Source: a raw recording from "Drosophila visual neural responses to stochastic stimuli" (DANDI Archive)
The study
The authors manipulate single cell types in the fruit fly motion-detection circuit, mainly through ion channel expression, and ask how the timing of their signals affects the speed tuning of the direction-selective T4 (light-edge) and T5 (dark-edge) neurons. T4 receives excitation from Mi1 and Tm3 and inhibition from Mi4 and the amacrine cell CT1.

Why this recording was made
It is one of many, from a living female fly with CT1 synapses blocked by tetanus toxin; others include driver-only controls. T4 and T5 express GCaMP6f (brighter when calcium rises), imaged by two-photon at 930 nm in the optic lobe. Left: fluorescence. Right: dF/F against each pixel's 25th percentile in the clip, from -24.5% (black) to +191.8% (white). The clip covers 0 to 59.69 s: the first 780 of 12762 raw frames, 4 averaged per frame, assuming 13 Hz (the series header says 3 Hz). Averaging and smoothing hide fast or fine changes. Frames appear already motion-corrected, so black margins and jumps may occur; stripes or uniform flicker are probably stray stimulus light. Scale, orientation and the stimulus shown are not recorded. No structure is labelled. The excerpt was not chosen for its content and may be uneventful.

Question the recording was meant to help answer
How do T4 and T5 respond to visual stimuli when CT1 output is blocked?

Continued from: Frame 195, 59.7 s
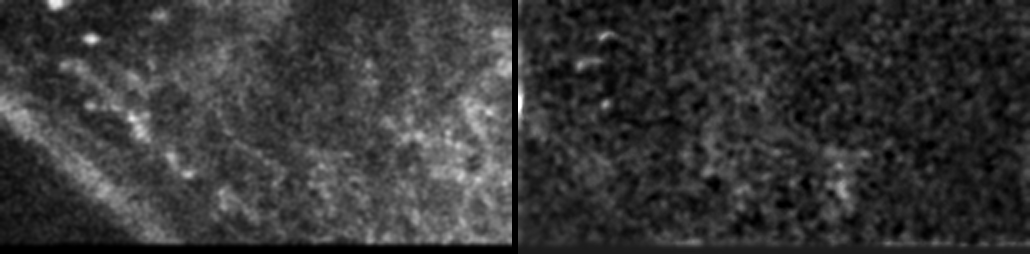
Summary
T4 and T5 compare delayed signals from neighbouring points in space, and depolarisation admits calcium that brightens GCaMP6f. CT1, normally inhibitory, was silenced here. Most neuropil stayed near baseline while small groups became active. Inner-band beads rose briefly at 0.6 to 1.2 s. One group between the inner band and terminal area was active from about 0.6 s, peaked near 4 s and cleared by about 10 s, while its centre moved toward the inner band by more than half the group's width. Paired sites beside the oval patch were active from about 18.2 s and fell steeply by 22.5 s; one outer-band end and a lower inner-band bead rose together, peaking at 21.2 s. A second, separate group was active from 24.9 s, dipped at 30.8 to 33.2 s, recovered by 34.5 s and largely cleared by about 41 s; the lower outer-band end rose and fell with its second bout. A small site nearer the inner band was active from about 35 s, weakened by 52 s and never fully cleared. Activity returned beside the second group's site by 57.8 s. Motion and focus shifts affected many weaker signals.

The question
This movie does not answer it. It shows that T4 or T5 processes can still produce local, multi-second calcium signals with CT1 output blocked: dF/F and raw fluorescence rise together at 4.0 and 36.6 s, with smaller paired sites at 19.1 s. Most of the neuropil is quiet in those frames, so blocking CT1 did not cause obvious continuous, widespread activity, although the within-clip dF/F baseline would hide a steady rise in calcium. The long signals cannot be put down to the block: in two other flies with CT1 blocked, local signals mostly lasted about one second, as in three driver-only controls for other cell types, against nearly four seconds here. No CT1 driver-only fly was available. The darkest tissue brightens and dims on much the same schedule in all six flies, probably stray stimulus light, so they probably saw a similar sequence, but the stimulus itself is unknown and T4 cannot be separated from T5. Speed tuning and any change in it cannot be judged.

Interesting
First, activity moves: the first group shifts steadily toward the inner band over about seven seconds, and activity around the second group later spreads the same way. A slowly moving stimulus or recruitment between columns could cause this. I am fairly sure of the first shift and less sure of the second. Aligning it to stimulus records, and imaging in darkness, would test it.

Second, distant sites rise together: the second group with the lower outer-band end from about 34 s, and the other outer-band end with an inner-band bead at 21.2 s. They may be dendrites and terminals of matching columns, or separate cells with shared input. I am moderately confident in the shared timing. Sparse T4-only or T5-only labelling would test it.

Third, the second group is active for about fifteen seconds, falls to a weak plateau and recovers. Its start and recovery fall near 25 and 34 s, when several other flies also respond, which hints at the stimulus; yet this fly shows nothing clear at 12 to 14 s, when most of them respond strongly. Fluctuating input or prolonged calcium entry could explain the length, and I have no evidence for a CT1 cause. Comparing event durations across many flies with CT1 driver-only controls would help.

